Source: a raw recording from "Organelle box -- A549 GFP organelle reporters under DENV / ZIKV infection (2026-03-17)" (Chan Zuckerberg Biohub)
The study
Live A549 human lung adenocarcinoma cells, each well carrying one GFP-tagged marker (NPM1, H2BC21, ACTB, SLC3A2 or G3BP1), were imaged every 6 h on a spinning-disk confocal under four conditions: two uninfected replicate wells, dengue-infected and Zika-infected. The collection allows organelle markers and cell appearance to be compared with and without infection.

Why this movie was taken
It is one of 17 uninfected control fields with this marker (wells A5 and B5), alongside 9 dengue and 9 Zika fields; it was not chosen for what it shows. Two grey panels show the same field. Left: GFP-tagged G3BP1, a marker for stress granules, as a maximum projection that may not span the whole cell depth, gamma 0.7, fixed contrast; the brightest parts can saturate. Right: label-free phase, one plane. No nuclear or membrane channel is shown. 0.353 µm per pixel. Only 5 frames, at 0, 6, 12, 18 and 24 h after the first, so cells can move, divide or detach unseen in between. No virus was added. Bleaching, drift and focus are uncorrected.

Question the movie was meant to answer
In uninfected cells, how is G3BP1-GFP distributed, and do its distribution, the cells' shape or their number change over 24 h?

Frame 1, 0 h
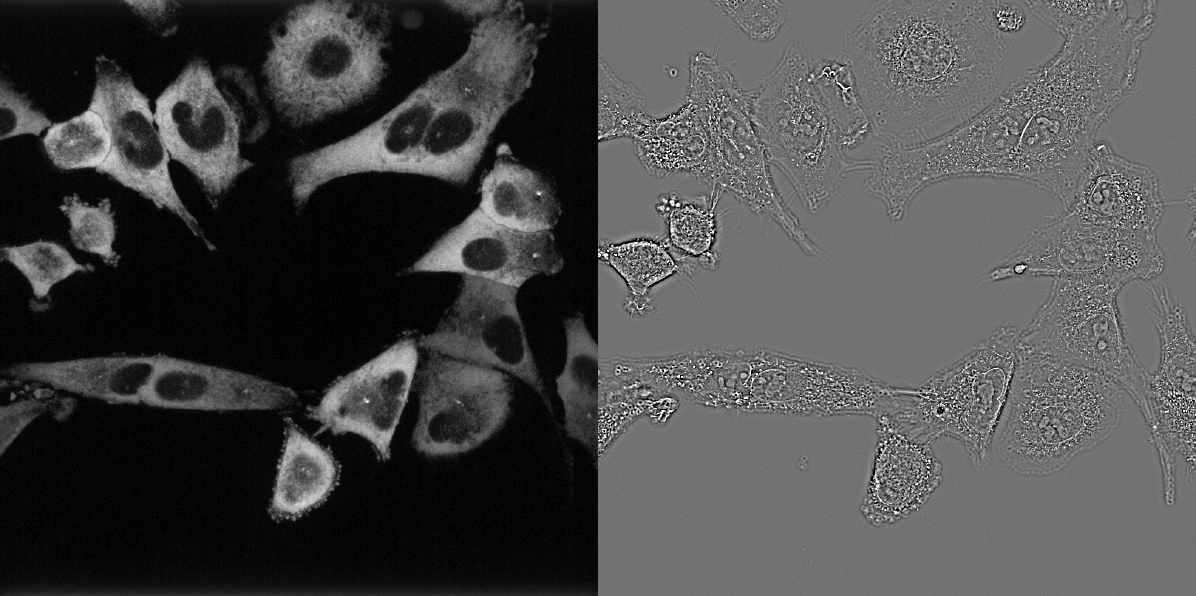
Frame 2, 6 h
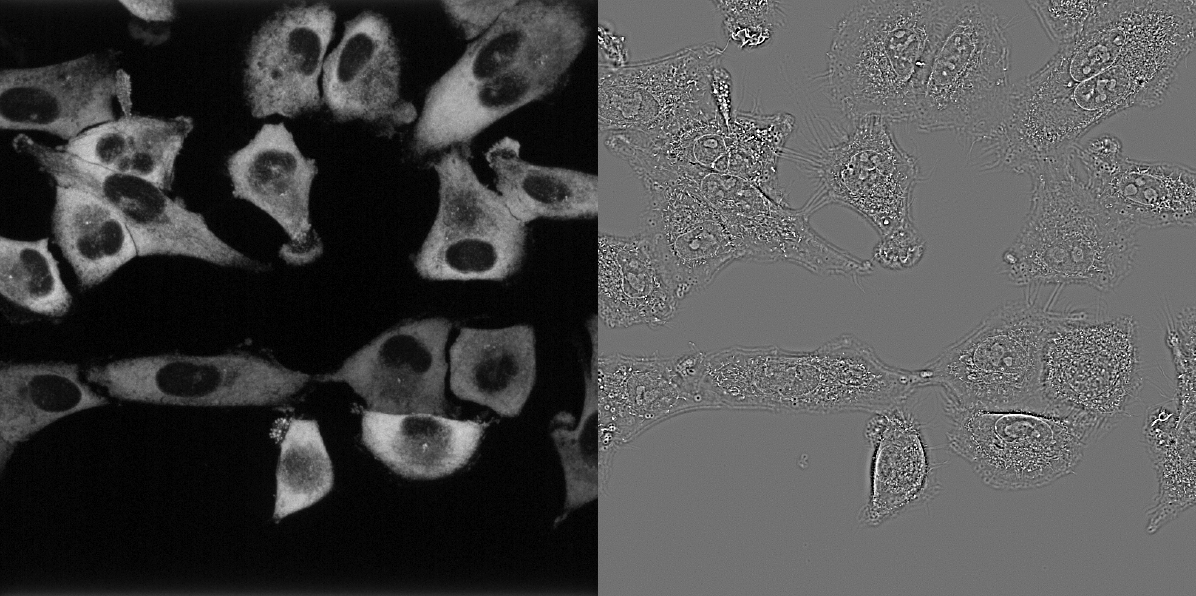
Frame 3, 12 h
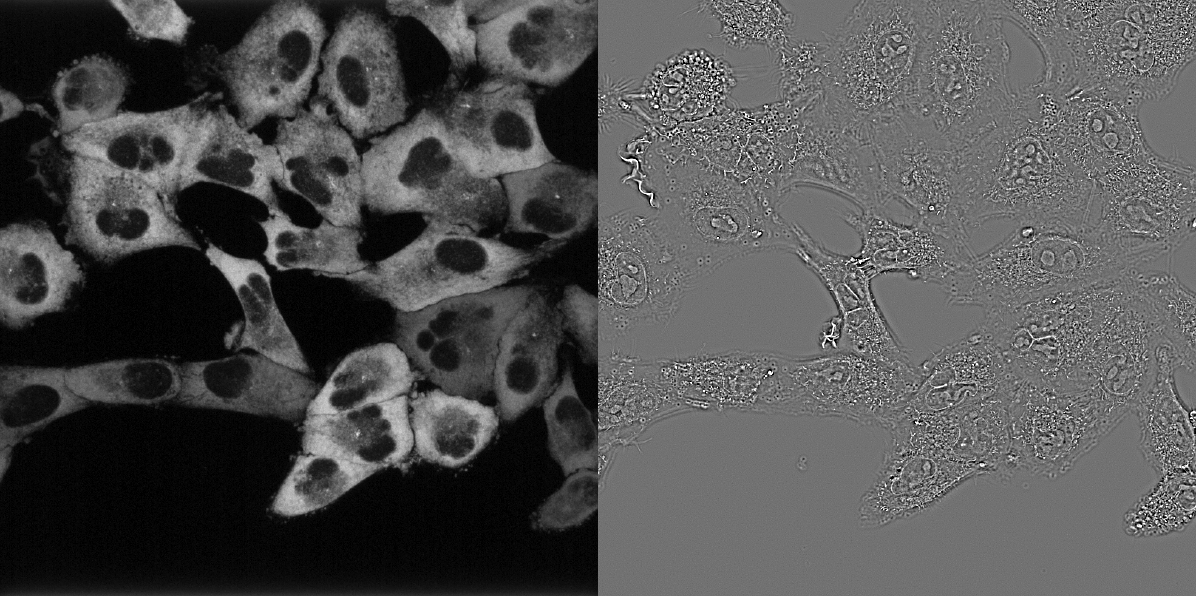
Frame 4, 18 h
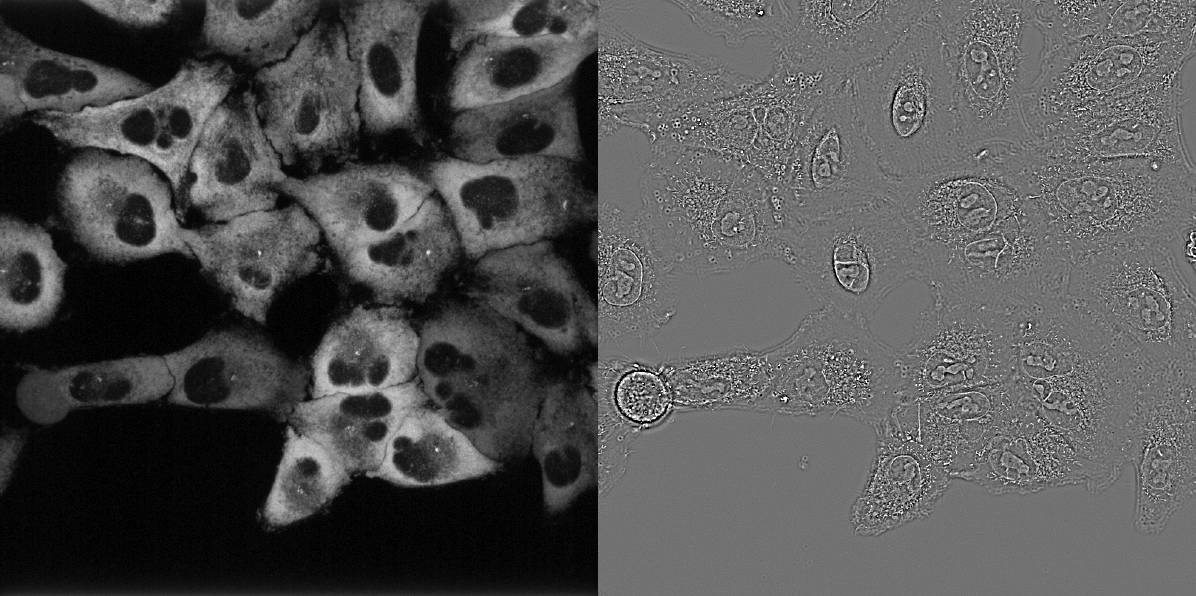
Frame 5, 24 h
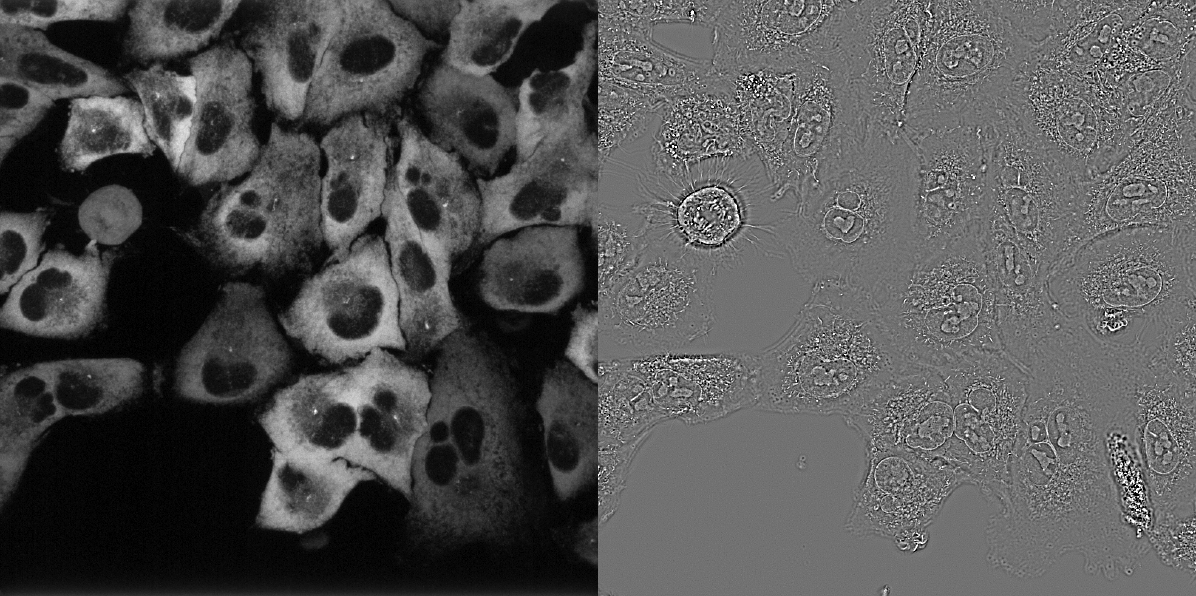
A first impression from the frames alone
The juxtanuclear speck sits inside a G3BP1-poor zone that the nucleus curves around. In the close-ups, several nuclei bend or split around a patch of cytoplasm that is dimmer and more mottled than the rest, with a compact, sometimes V-shaped or elongated, G3BP1 speck within it. The notes treat notches and specks mostly as separate features. Together they suggest one structure: a centrosome, Golgi or lysosome-rich region that excludes diffuse cytosol, indents the nucleus and holds a G3BP1-containing body. Dense organelles in the perinuclear centre are established; that this region shapes these nuclei, and what the speck is, are inference. Aggregated tag gathered at the centrosome (an aggresome) would look the same.

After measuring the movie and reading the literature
Nuclei dent beside a dim, granule-filled cell centre
In uninfected lung cancer cells, where a tiny bright speck (possibly of the stress-granule protein G3BP1) is detected beside the nucleus, it usually sits in a dimmer, granule-rich patch of cytoplasm, and dents in the nucleus tend to face it; what the speck is, and whether the patch causes the dents, is untested.

The tests that would establish cause and identity could not be run: there is no organelle marker, untagged control, z-stack or microtubule perturbation. What follows is an association in four uninfected movies from two wells.

In these A549 cells G3BP1-GFP is mostly diffuse in the cytoplasm. The first reader noticed a small bright speck within a dimmer, mottled patch that the nucleus bends around. This is plain in the named cells at 18 and 24 h, and also at 0 h.

I compared each detected speck with random points at the same distance from the same nucleus. About 89 of 93 (cell-frames, with cells recurring) lay in a dimmer zone, at a median 0.65 of matched points. About 49 of 73 lay within 45° of the deepest nuclear concavity (matched rank 0.27). The averaged map shows a dim zone of about 5-8 µm radius with the nucleus flattened towards it; control points show neither. Granular phase texture is raised there, and GFP falls where texture rises within cells (median rho -0.36, 149 or so of 180).

Several results go the other way. About 24 of 73 notches point elsewhere. Smooth nuclei have an equally dim zone (0.62 against 0.68), so the zone does not by itself dent a nucleus. Without the filter, which I set after seeing the first results, the notch bias weakens to rank 0.37 and is not significant in one movie. Texture at the speck is weak and absent in one movie. The detector found specks beside only a minority of nuclei, so I do not claim that every cell has one.

Processing could contribute. A maximum projection of limited depth can make a tilted nucleus or thin cytosol look like a notch or dim patch, and in one cell the GFP-dark area does run past the phase nuclear edge. Averaging smooths and rounds the zone, so its symmetry is not evidence. But zone and notch are visible in single unaveraged cells, and granules fill notches in phase.

The best reading is ordinary architecture: the juxtanuclear organelle centre displaces cytosol (about 80%). Whether it shapes the nucleus (about 35%) or settles into an existing hollow is unknown. The speck may be a condensate, an aggregate or autofluorescent material; my brightness test did not decide.

The nearest opened paper uses A549 G3BP1-GFP knock-in cells under stress and counts multi-focus cells only. The organelle centre is known. What is left is the measured association, largely expected.

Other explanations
1. Projection geometry (nucleus tilted above or below dim cytoplasm, or locally thin cytosol). For: some GFP edges are graded, and in the cell at 430,454 (frame 4) the GFP-dark area runs past the phase nuclear edge into granular cytoplasm. Against: the dim zone reaches beyond the nucleus in single cells, overlaps granules, and is as strong beside smooth nuclei. Cannot be excluded without the stack. Sole cause about 10-15%; contributor to apparent notch depth about 50%.
2. Aggresome of tagged protein at the centrosome. For: compact, juxtanuclear; would look the same. Against, weakly: tiny, often several separate dots, within a wide zone. About 20% for the speck.
3. Autofluorescent lysosomal or lipofuscin material. The brightest local contrast rises weakly with cytoplasmic level (rho 0.32) but the negative-contrast control does too (0.45), so the test does not decide. About 25% for the speck.
4. Small G3BP1 condensate at the centrosome. No marker or stress test. About 25%. The remaining 30% for the speck is left unassigned.
5. Nuclear hollow formed first (for example after division), with organelles gathering in it. Fits equally; 6 h frames cannot order the events. About 40% for the notch.
6. Random placement. Rejected by the matched controls.
7. Detection bias favouring dim zones. Absolute-contrast detection agrees with the normalised one.

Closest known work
Nearest opened: PMC12978184 (passages only), A549 G3BP1-GFP knock-in cells under a chemical stressor. Same kind of reporter and cell line; counts only cells with at least three foci of at least twofold intensity, so a single juxtanuclear speck would not score. Passages returned describe no speck, dim zone or notch. What is left as new is the measured association of speck, dim zone and notch in uninfected cells.
PMC13288479 (opened, passages only): Zika and West Nile virus in A549; replication vesicles cluster on one side of the nucleus at the microtubule-organising centre with aggresome features. Concerns infected cells; passages returned report no G3BP1 speck or nuclear notch in mock cells.
PMC7290758 (abstract only): Golgi-centrosome arrangement in human cells, compact in G1. Supplies the organelle centre; no G3BP1.
PMC4113106 (opening only): centrosome-Golgi review.
PMC8586448 (abstract only): G3BP1/2, the TSC complex and lysosomes; a possible reason for G3BP1 near lysosomes.
PMC5144149 (abstract only): GFP-tagged caveolin-1 aggresomes mistaken for Golgi; precedent for the aggregate rival.
PMC4350100 (abstract only): nuclear lobulation after YB-1 knockdown; a different cause.

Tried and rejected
- Untested because the data do not allow it: organelle identity, autofluorescence by untagged control, z-order of nucleus and dim zone, cause by perturbation, order of events. Cells were not tracked between frames.
- First full run returned no output, probably a time-out; rerun lighter.
- Unfiltered detections included specks on nuclear edges and gave some undefined medians; the filter was set after seeing them, and it strengthens the notch result.
- Texture per speck: weak overall, null in uninfected1_3.
- Speck contrast against cell brightness: undecided.
- One rounded, probably mitotic cell (24 h): no clear pair of specks.
- Panel offset: phase starts at column 598, residual mostly 0-2 px; a check overlays are shifted about 2 px.
- Infected movies viewed, not measured.

